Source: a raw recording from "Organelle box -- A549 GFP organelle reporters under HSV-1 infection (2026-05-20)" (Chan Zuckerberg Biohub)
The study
Live human lung adenocarcinoma cells (A549), each well carrying one GFP-tagged organelle marker, are filmed uninfected or with mCherry-tagged herpes simplex virus 1 (HSV-1) at MOI 3.

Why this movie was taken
It is one of 16 fields of infected well C5, part of a collection imaging different organelles with and without virus; nobody chose it for what it shows. Nine uninfected fields (well D5) share the marker and contrast. Top left: GFP-RAB11A, a marker for recycling endosomes, as a maximum projection that may not span the whole cell depth. Top right: label-free phase, reconstructed from brightfield, one plane. Bottom left: the virus's mCherry, which fills infected cells, one plane. Bottom right: Hoechst (DNA), one plane. Spinning-disk confocal, 0.349 µm per pixel. Eight frames, at 0, 3, 6, 9, 12, 15, 18 and 21 h after virus was added; cells can move, divide or detach unseen between frames. Fluorescence is shown at fixed contrast with gamma 0.7, and the brightest parts can saturate. There is no correction for bleaching, drift or focus. Fields of one well may overlap and are not independent replicates.

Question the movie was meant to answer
Do the RAB11A signal, cell shape, nuclei and viral mCherry change over 21 h after virus is added, and if so when and in which cells?

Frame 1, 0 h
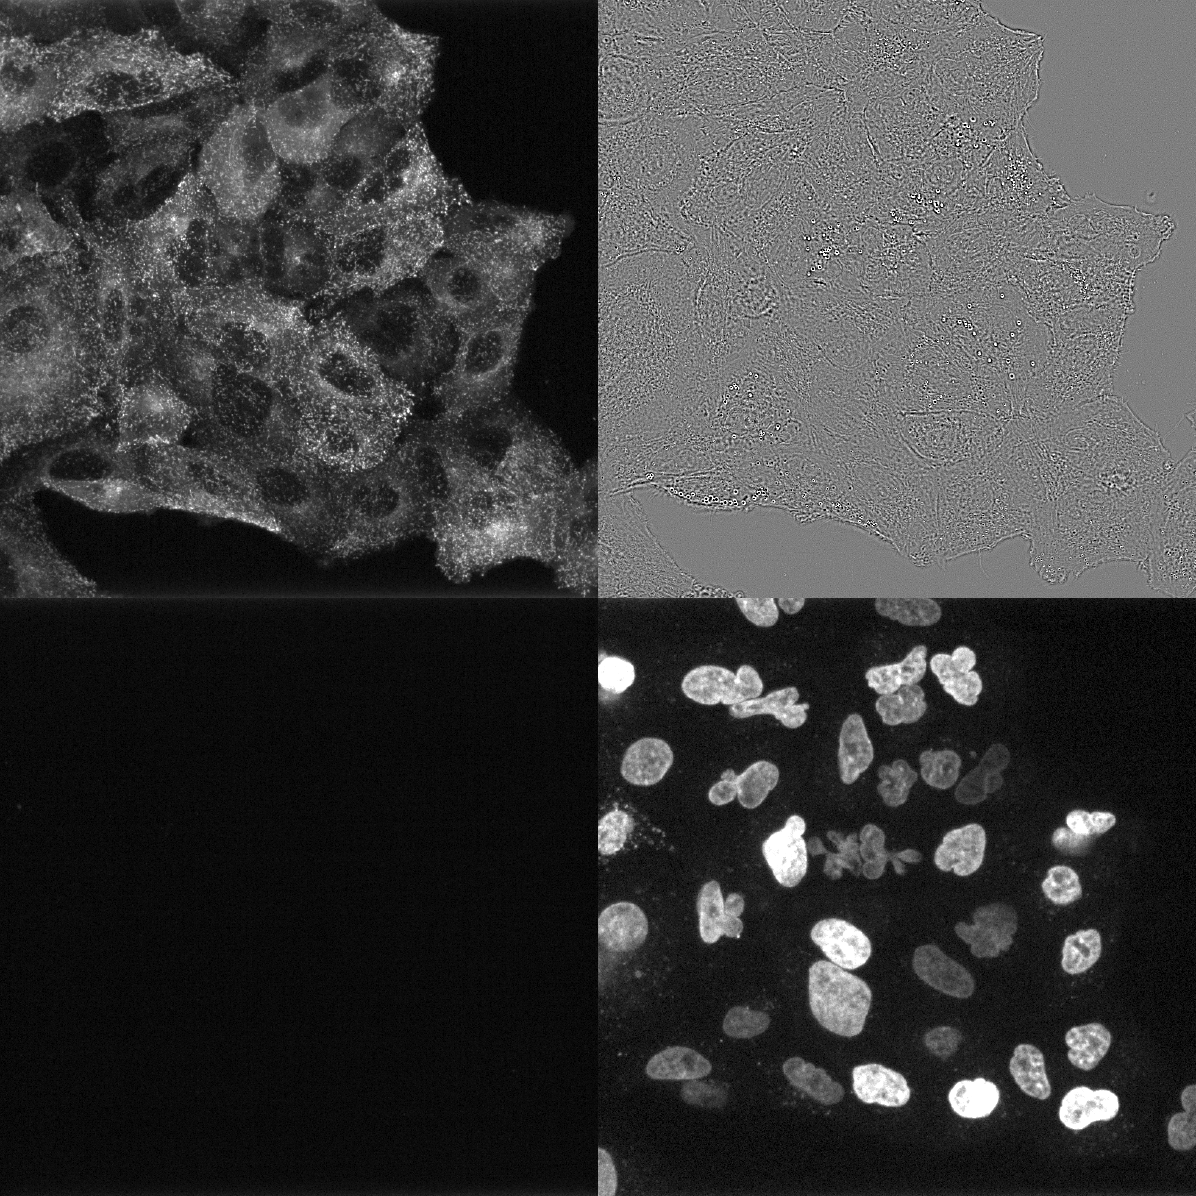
These A549 cells are an epithelial island, spread flat and joined edge to edge, with free margins facing bare substrate. RAB11A is a small GTPase on recycling endosomes, which carry internalised receptors and membrane back to the cell surface along microtubules and actin, often by way of a cluster near the centrosome. Here GFP-RAB11A marks fine puncta scattered through the cytoplasm, with brighter juxtanuclear foci in some cells that are probably such clusters. Puncta also gather near some free edges, while nuclei stay dark. A diffuse haze probably includes cytosolic RAB11A, and its level differs between cells.

HSV-1 delivers its DNA to the nucleus, replicates there, then acquires its final envelope from cytoplasmic membranes. In other work, RAB5 and RAB11 depletion impaired that envelopment, so infection could both use and disturb this compartment.

At 0 h no cell shows mCherry above background, as expected before viral genes are expressed; this does not tell us which cells have taken up virus. Many nuclei are already lobed, and one group near the island's centre is strikingly fragmented or multilobed. Such shapes this early are unlikely to be viral damage, so later changes must be judged against this irregular baseline, and against the uneven Hoechst brightness between nuclei.

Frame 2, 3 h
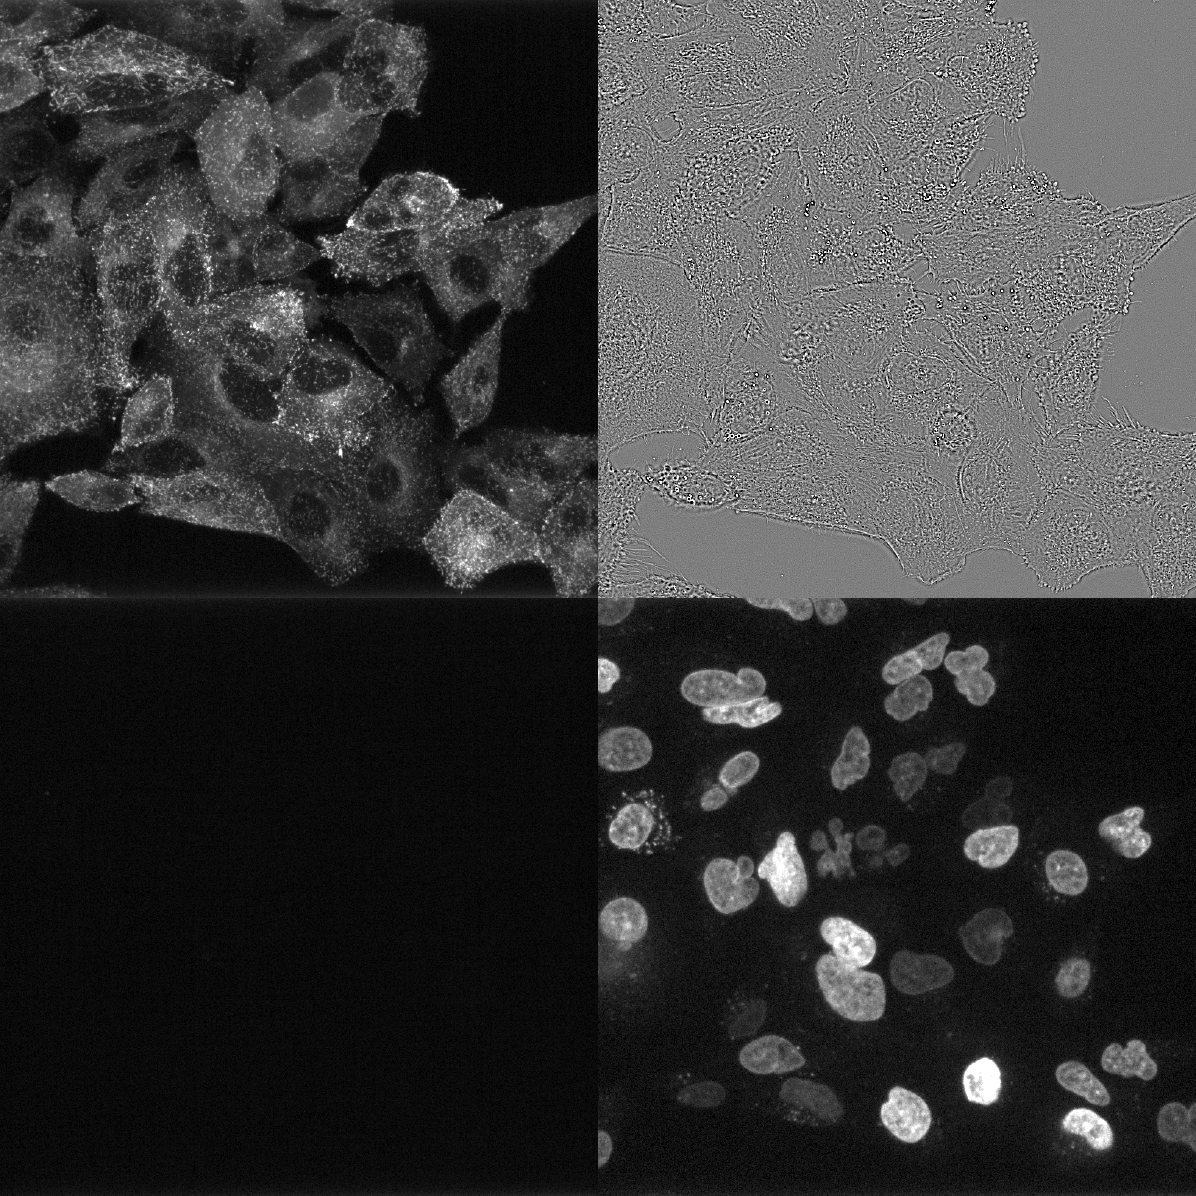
The island's cells are pulling in and loosening from one another, before any detectable viral mCherry. Margins that were broad and flat at 0 h are now narrower, with thin retraction fibres still anchored to the substrate, and gaps have opened near the right and lower-left edges. Some dark spaces in the RAB11A view still have cell texture in phase, so they may be dim or thin cells rather than true gaps.

Contraction with weakened adhesion would explain this. RAB11A-labelled cells cover about 74% of the field, down from 79%, and two sister infected fields also lost cover, one only slightly. Three uninfected fields gained cover over the same 3 h, so ordinary migration is an unlikely cause. Early viral genes could be acting, as HSV-1 is known to make cells round up, but stress from adding the inoculum is not excluded.

RAB11A remains punctate and excluded from nuclei. Puncta crowd along the borders of several contracted cells, perhaps simply because the same endosomes occupy a smaller area. The multilobed nuclear group persists, supporting a pre-existing irregularity. Most nuclei look somewhat dimmer, as in the uninfected wells, so bleaching or dye loss is the likely cause.

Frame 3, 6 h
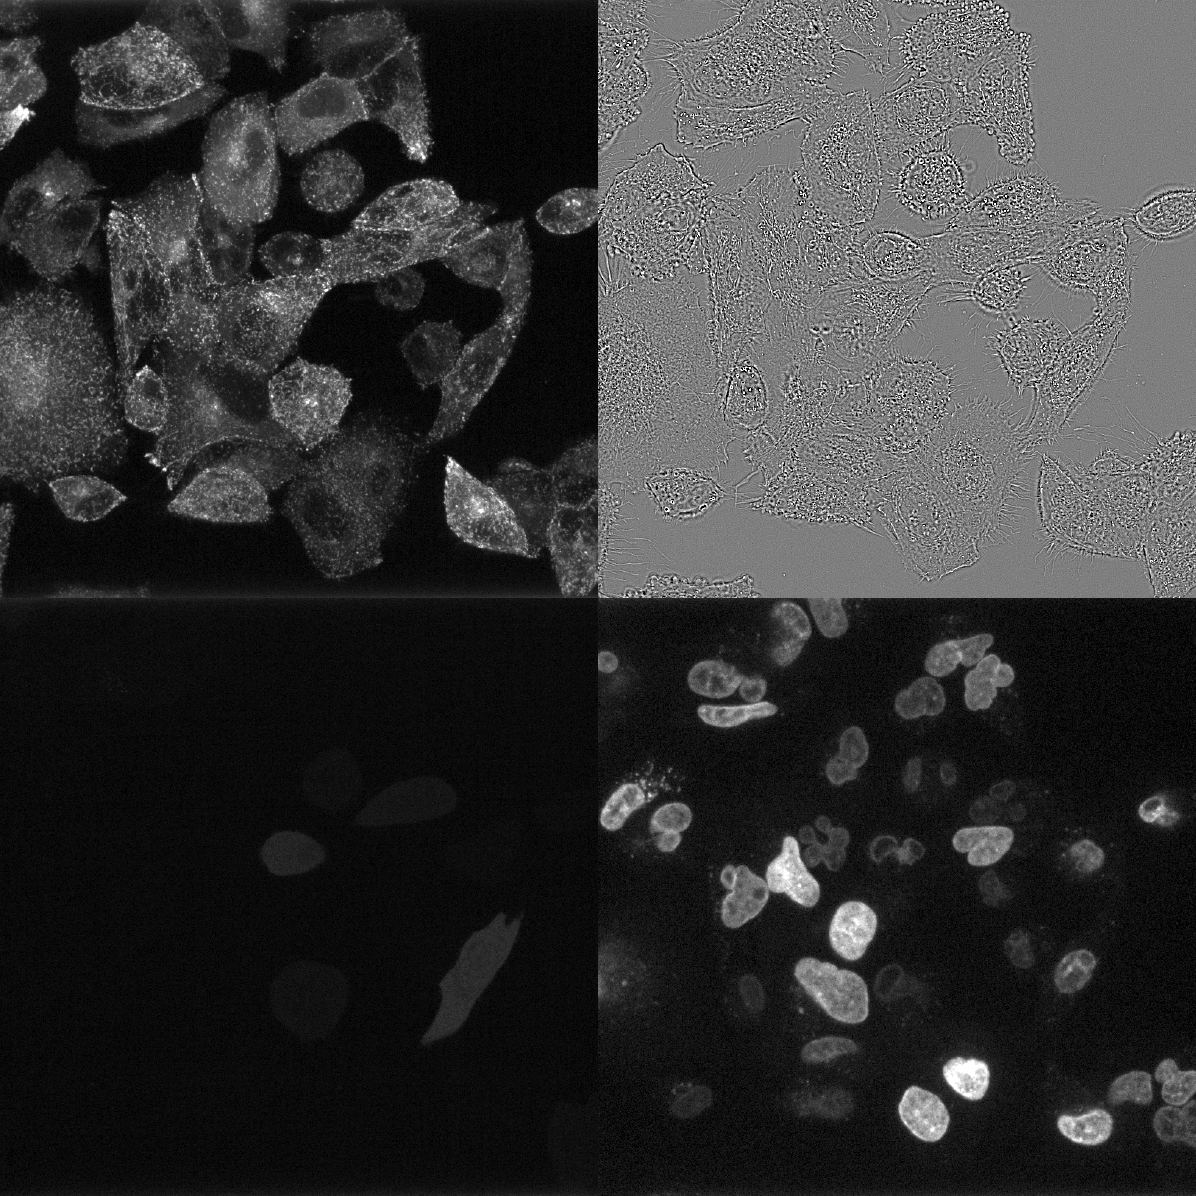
Infection is now producing detectable viral protein, but unevenly. mCherry fills two cells clearly, a small compact one near the island's centre and a spindle-shaped one at its right, and a few others faintly. The onset is therefore staggered, perhaps because cells differ in viral dose or in when entry and transcription succeed; cells without signal may still be infected.

In several mCherry-positive cells, Hoechst has retreated to a thin rim or crescent around a dim interior, where nuclei were more evenly stained at 3 h. Viral replication compartments pushing host chromatin outward would explain this, as known for HSV-1, though DNA replication is not labelled here. One half of the multilobed group shows it; the other half, outside that cell, does not.

Contraction has spread, with wider gaps, rounding and retraction fibres. It includes cells without visible mCherry, while a large cell at the left stays flat. RAB11A remains punctate, denser in many compact cells, with no consistent redistribution specific to mCherry-positive cells.

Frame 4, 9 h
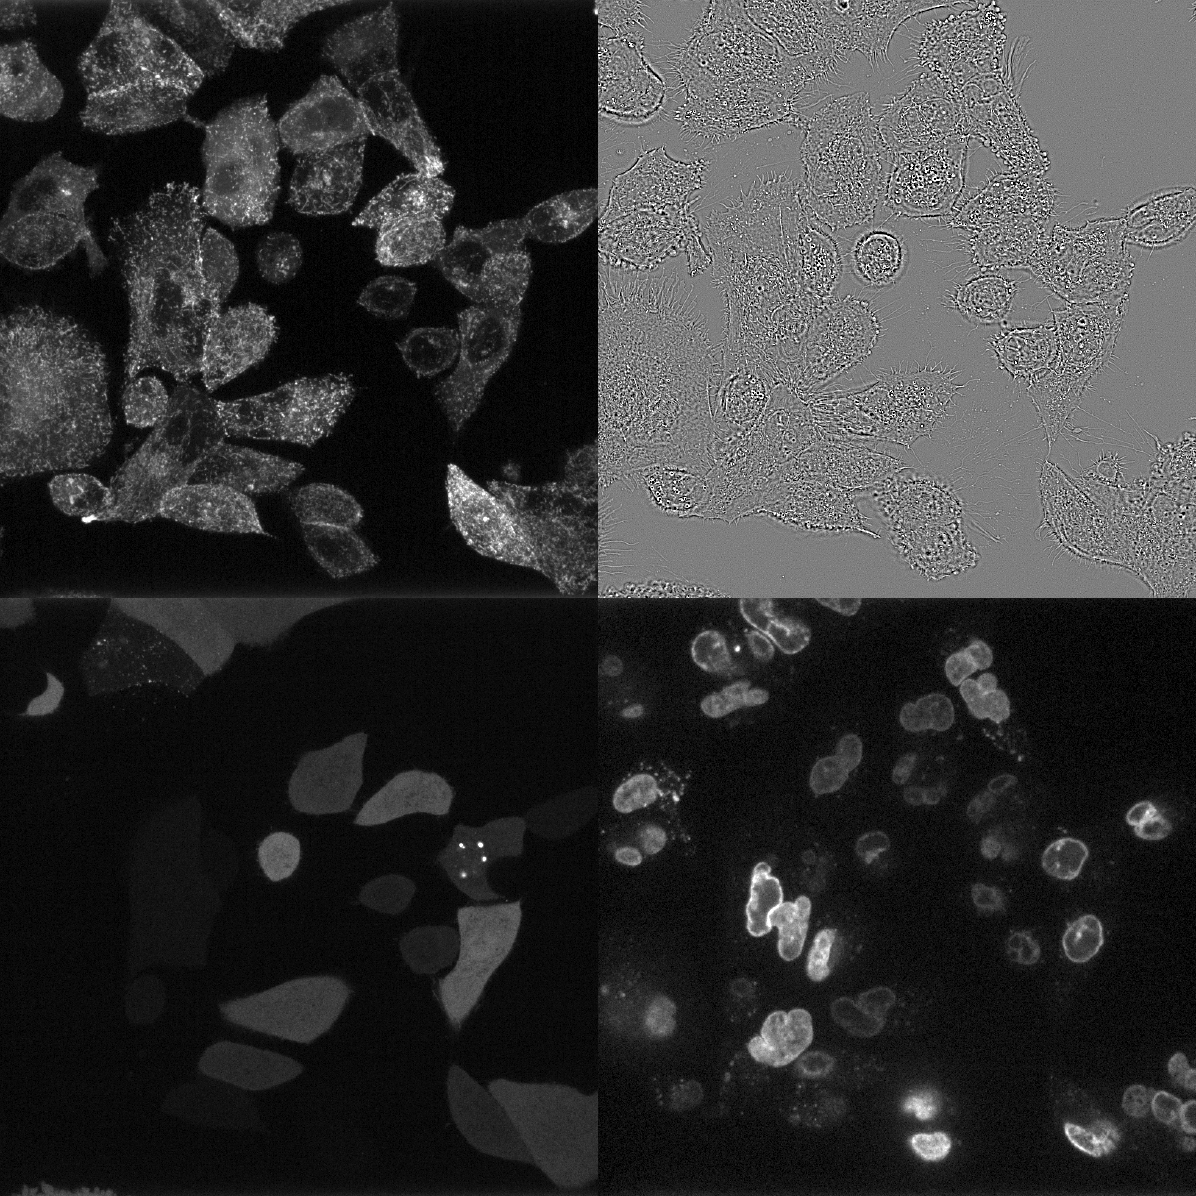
Viral gene expression is now spreading quickly through the island: mCherry fills more than a dozen cells, against about five at 6 h, and the early positives have brightened. The large flat cell at the left, its contracted neighbour and several upper-centre cells remain without signal, so the onset is still staggered.

Neighbouring cells may already be joining. Two irregular nuclei that lay on either side of a RAB11A-lined border at 6 h now touch inside one tall central outline, which holds the same faint mCherry from end to end. Viral fusion would explain this, though overlap is not excluded.

Both of those nuclei now carry Hoechst in a rim around a dim interior, as do several other mCherry-positive nuclei, while several negative cells keep more even staining. This strengthens the reading that viral replication compartments are displacing chromatin, probably before mCherry peaks.

Contraction is less specific. The first compact positive cell is now nearly spherical, but two broad cells at the lower margin also shrank sharply without clear mCherry. RAB11A remains punctate in both groups. Bright mCherry spots in two cells could be aggregates or lysosomal accumulation; their identity is unresolved.

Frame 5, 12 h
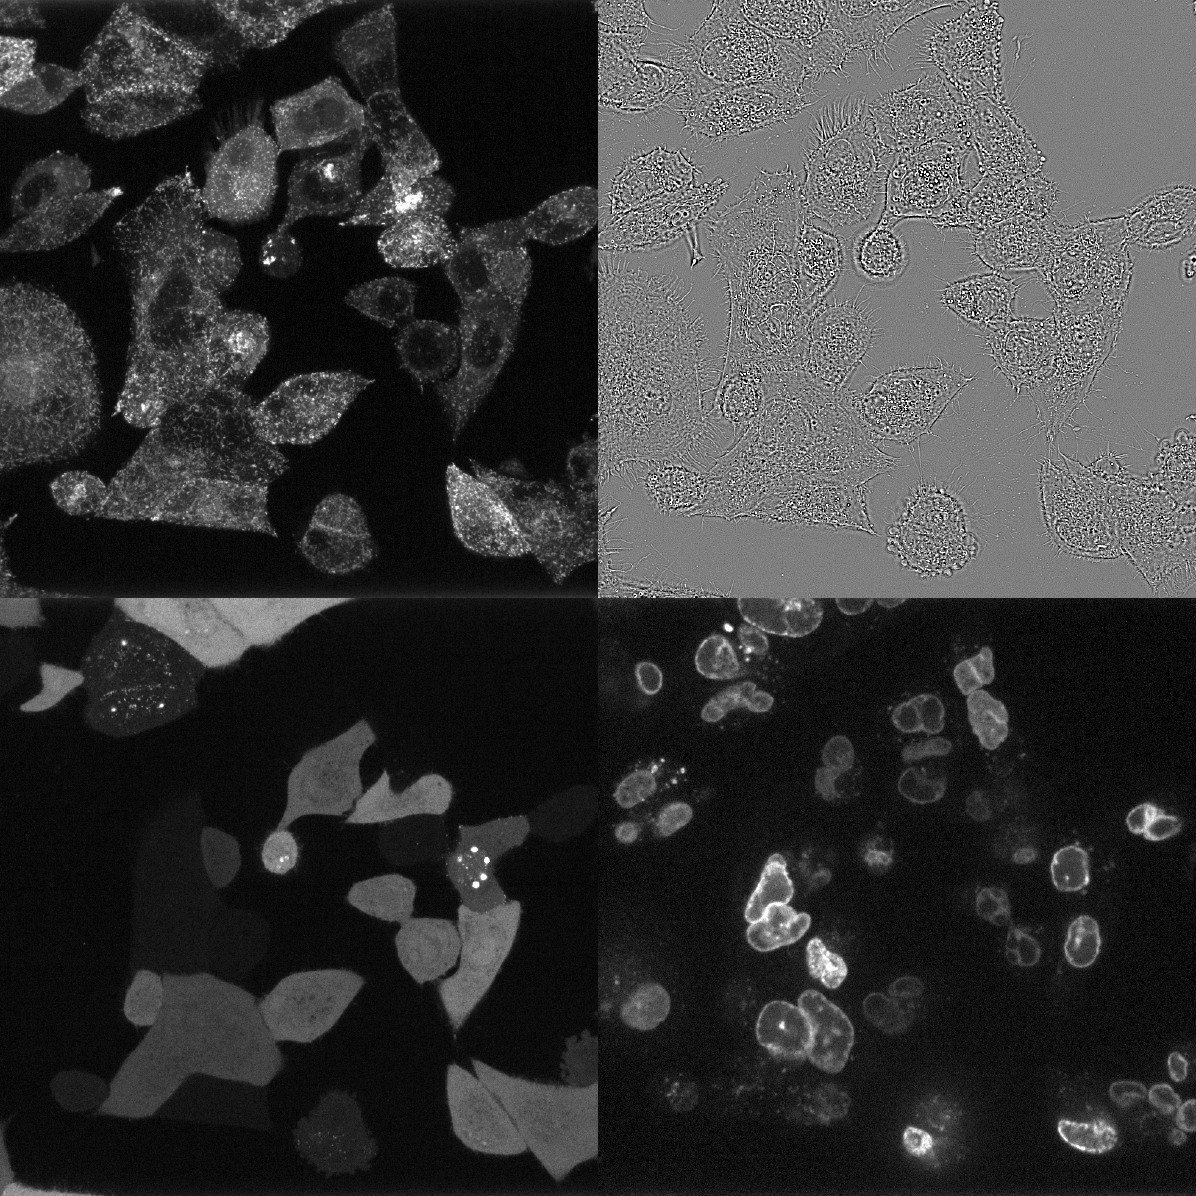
HSV-1 gene expression keeps recruiting cells. Earlier positives are mostly brighter, and mCherry now appears faintly, with puncta, in the lower-margin pair that had shrunk without it at 9 h. Contraction there probably preceded detectable reporter. The large flat left cell and several upper-centre cells remain negative, even one that has just contracted onto retraction fibres.

Another pair of cells has probably joined. At lower centre, a small positive cell and its unlabelled broad neighbour are now one outline with the same mCherry level throughout. The two large rimmed nuclei inside are probably the lobes of the broad cell's bright nucleus, parted and swollen, because together they hold about as much Hoechst as it did; the small cell's dim nucleus is no longer distinct. Viral fusion fits the shared mCherry best, but overlap is not excluded. The rounded cell is linked to a positive neighbour by an mCherry-filled bridge, yet the rounded cell stays far brighter, so their cytoplasms mix slowly or not at all.

RAB11A now forms bright clumps in that rounded cell, its bridged partner and another strong positive, as if endosomes gathered at a trafficking or assembly centre. A faint cell shows one too, whereas other strong positives remain punctate, so clumping does not simply follow mCherry level. Chromatin rims remain common, including in an mCherry-negative cell, while the large left nucleus stays even.

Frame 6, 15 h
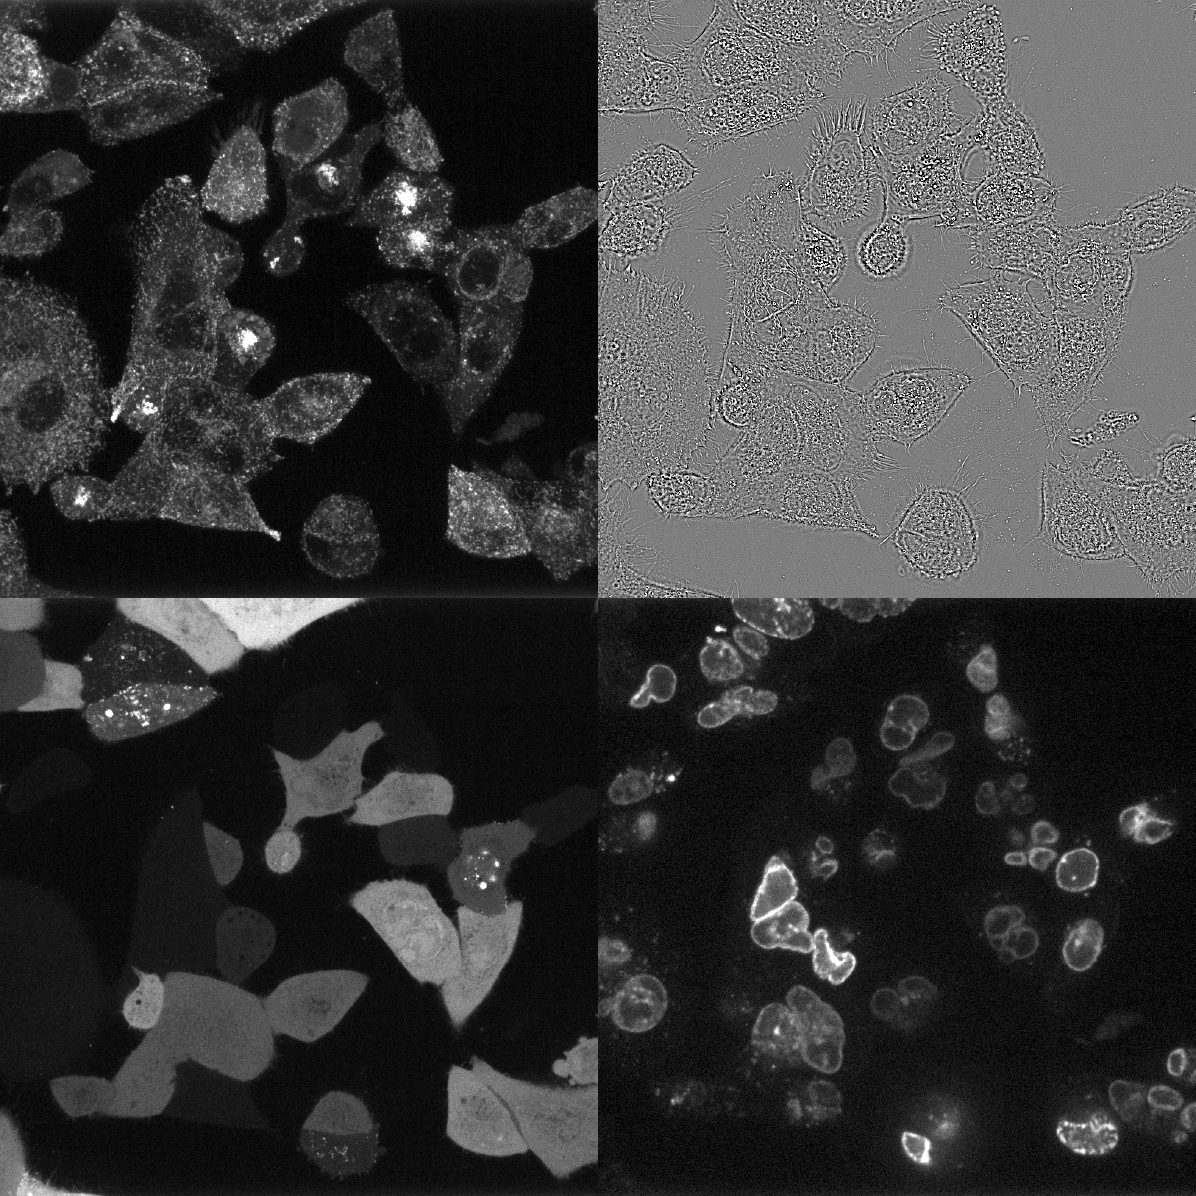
Viral gene expression has now reached late responders, and chromatin follows in step: the large flat left cell shows its first faint mCherry while its previously even nucleus takes on a rim, and two upper-centre cells also turn faintly positive. The contracted cell on retraction fibres there remains negative.

RAB11A endosomes are gathering more clearly. Dense juxtanuclear clumps have formed or tightened in several cells, including ones with only weak or moderate mCherry, while the strong positives at lower right stay punctate. In one cell the nucleus now curves around the clump, and nuclear lobes surround others. Microtubule-based collection near the centrosome could produce this, possibly at a site of viral envelopment, but neither is labelled.

Fusion gains support. Two separate positive cells right of centre now form one outline with even mCherry and closely paired nuclei, although overlap is not excluded. The lower-margin pair keeps a sharp boundary between unequal mCherry levels, so contact alone does not mix cytoplasms.

